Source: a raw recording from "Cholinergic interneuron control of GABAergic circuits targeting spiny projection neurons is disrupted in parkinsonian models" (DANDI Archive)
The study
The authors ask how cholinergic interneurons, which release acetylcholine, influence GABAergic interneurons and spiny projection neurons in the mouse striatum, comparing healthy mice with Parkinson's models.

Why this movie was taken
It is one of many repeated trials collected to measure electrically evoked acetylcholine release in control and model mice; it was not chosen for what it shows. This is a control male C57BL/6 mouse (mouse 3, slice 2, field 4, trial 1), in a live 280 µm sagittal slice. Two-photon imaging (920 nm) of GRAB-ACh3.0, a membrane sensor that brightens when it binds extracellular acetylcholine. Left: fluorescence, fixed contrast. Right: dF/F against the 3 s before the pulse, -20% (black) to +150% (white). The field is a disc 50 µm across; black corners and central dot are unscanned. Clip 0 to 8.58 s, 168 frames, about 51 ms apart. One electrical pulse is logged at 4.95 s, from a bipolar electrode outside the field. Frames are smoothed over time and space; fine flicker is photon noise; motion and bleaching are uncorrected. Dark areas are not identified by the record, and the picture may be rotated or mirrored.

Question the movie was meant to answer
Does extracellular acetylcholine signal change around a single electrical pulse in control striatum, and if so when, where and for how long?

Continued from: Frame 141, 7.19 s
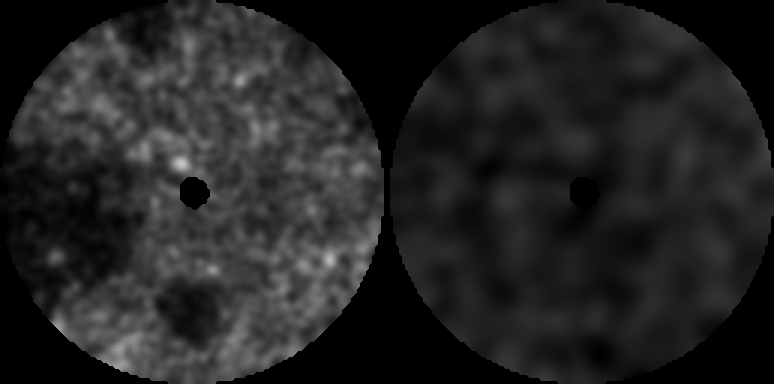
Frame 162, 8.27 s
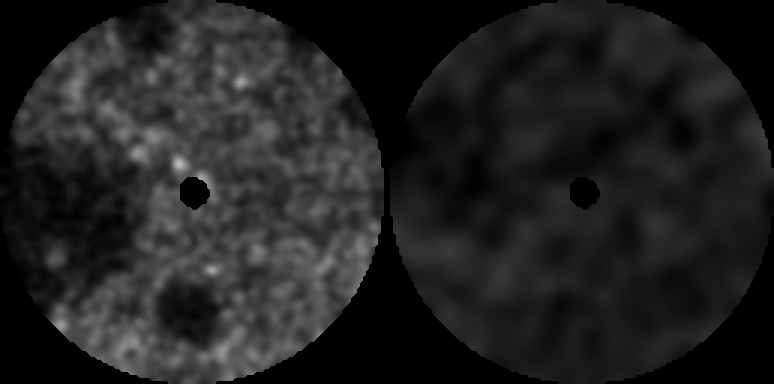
The striatal neuropil stays at rest to about 3.3 s after the pulse. GRAB-ACh3.0 remains near its pre-pulse baseline, with no second shared rise and no sustained dip, so the evoked acetylcholine was a single transient that peaked within about 0.1 s, halved by about 0.2 s and was essentially gone by 0.7 s. The axons and cholinesterase have probably kept their earlier balance since then, although this one trial cannot show whether the axons would release as strongly to another pulse.

Two small bright patches in and just beyond the smaller dark area at 7.91 s are gone by 8.12 s. They count as flicker, made larger by the dim baseline there. Lows along the large dark area's upper margin again shift place, giving no evidence of locally reduced acetylcholine.

The strand returns by 8.27 s as a beaded row leading to the central spot, so my doubt about its continuity was probably too strong. Without a matching dF/F rise, it is more likely a sensor-bearing process than a site of renewed release.

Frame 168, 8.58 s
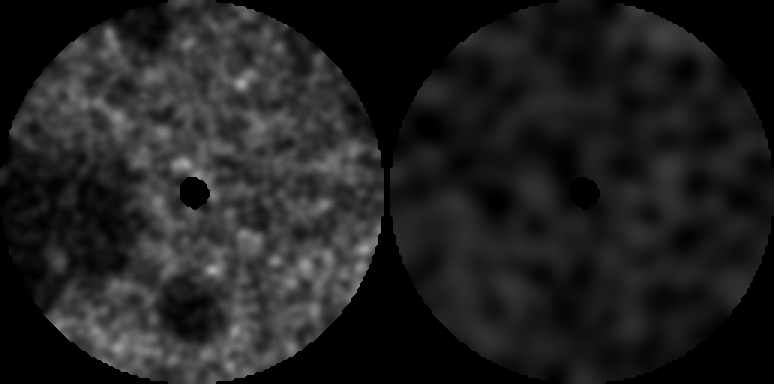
The striatal neuropil is still at rest when the recording ends, about 3.6 s after the pulse, with GRAB-ACh3.0 near its pre-pulse baseline and neither a second shared rise nor a sustained dip. The mottling in dF/F is stronger at 8.58 s, but highs and lows lie side by side throughout the field. That is flicker, probably because smoothing has fewer frames to average at the end of the clip, rather than many local releases.

The strand's beads fade after about 8.43 s and its central spot dims, with a small dF/F low beside it. A slight focus shift or noise explains this better than lost acetylcholine, and my last note was too confident about the strand's continuity.

In this trial, then, one pulse evoked one brief, field-wide acetylcholine transient, probably from many cholinergic axons releasing together before cholinesterase cleared it. Any unchanging background tone remains unmeasured.

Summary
Cholinergic axons fill the striatal neuropil and release acetylcholine, which diffusion and cholinesterase remove; GRAB-ACh3.0 on nearby membranes reports what remains outside cells, with some lag. From 0 to 4.83 s the tissue stayed at rest, with shifting flicker and a slow field-wide decline of about 5%, probably bleaching. A shared rise appeared in the central neuropil at 4.88 s, slightly before the logged 4.95 s pulse, because temporal smoothing spread the evoked response backward; undoing it leaves no clear rise before the scan pass that contained the pulse. The signal climbed steeply at 4.93 s and peaked around 4.98–5.03 s, roughly 80–90% above baseline across the neuropil, as expected if the pulse made many axons release together. Centre-to-rim timing differences followed the likely scan order, rim early and centre late in each pass, so they do not show spread. Most of the large dark area responded little. The tissue also jumped by about 0.2–0.3 µm at the pulse and eased back to about 0.1 µm by 8.3 s, too little to make the rise but enough to leave small lows and highs at edges. Clearance then dominated: the central signal halved by about 5.14 s, the neuropil averaged about 18% at 5.34 s and about 5% at 5.65 s. The tissue stayed near baseline to 8.58 s, without a second shared release.

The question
Yes: extracellular acetylcholine signal rises around the pulse. Frames without a shared rise to 4.83 s, the rise at 4.88–4.98 s and the fall from 5.03 to 5.65 s show one transient lasting about 0.7 s. It fills the neuropil of the 50 µm field and is weak over most of the large dark area. The movie answers when, where and how long clearly for this trial at this scale. It answers only partly for exact onset, which smoothing blurs to about one frame, and for true acetylcholine lifetime, which the sensor prolongs. One trial, without an unstimulated or blocked control, cannot prove causation or represent control mice generally.

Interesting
1. The neuropil signal lost about 20–25% of its remainder per frame from 5.09 to 5.34 s, a decay constant near 0.2 s. This mixes clearance with sensor unbinding. Cholinesterase probably contributes, since inhibiting it lengthens evoked GRAB-ACh3.0 signals in striatal slices (PMC13449880). Confidence is high for the decay and low for each share. Partial cholinesterase inhibition here, and the sensor's measured off-rate, would separate them.

2. A small spot inside the large dark area rose to about 75–80%, peaked a frame later than neuropil scanned at the same time, then held near 30–35% from 5.24 to 5.70 s while the neuropil emptied. A patch on the bright strand above the centre also held, and both fell together by 5.86 s. These could be sensor-bearing processes with slower local clearance, or a change of focus that came with the tissue's jump. Confidence is moderate that they respond, low for the reason they lasted. Repeated trials, motion correction, a z-stack and a cell-body or myelin label would test this.

3. No clear dip followed the transient, although cholinergic interneurons often pause after synchronous activity. The field settled about 1% low, as bleaching alone would predict. Either no pause occurred, or resting tone was too low for one to show. Confidence is low, since noise could hide a few percent. Trial averaging, simultaneous interneuron recordings and sensor block to measure tone would help.

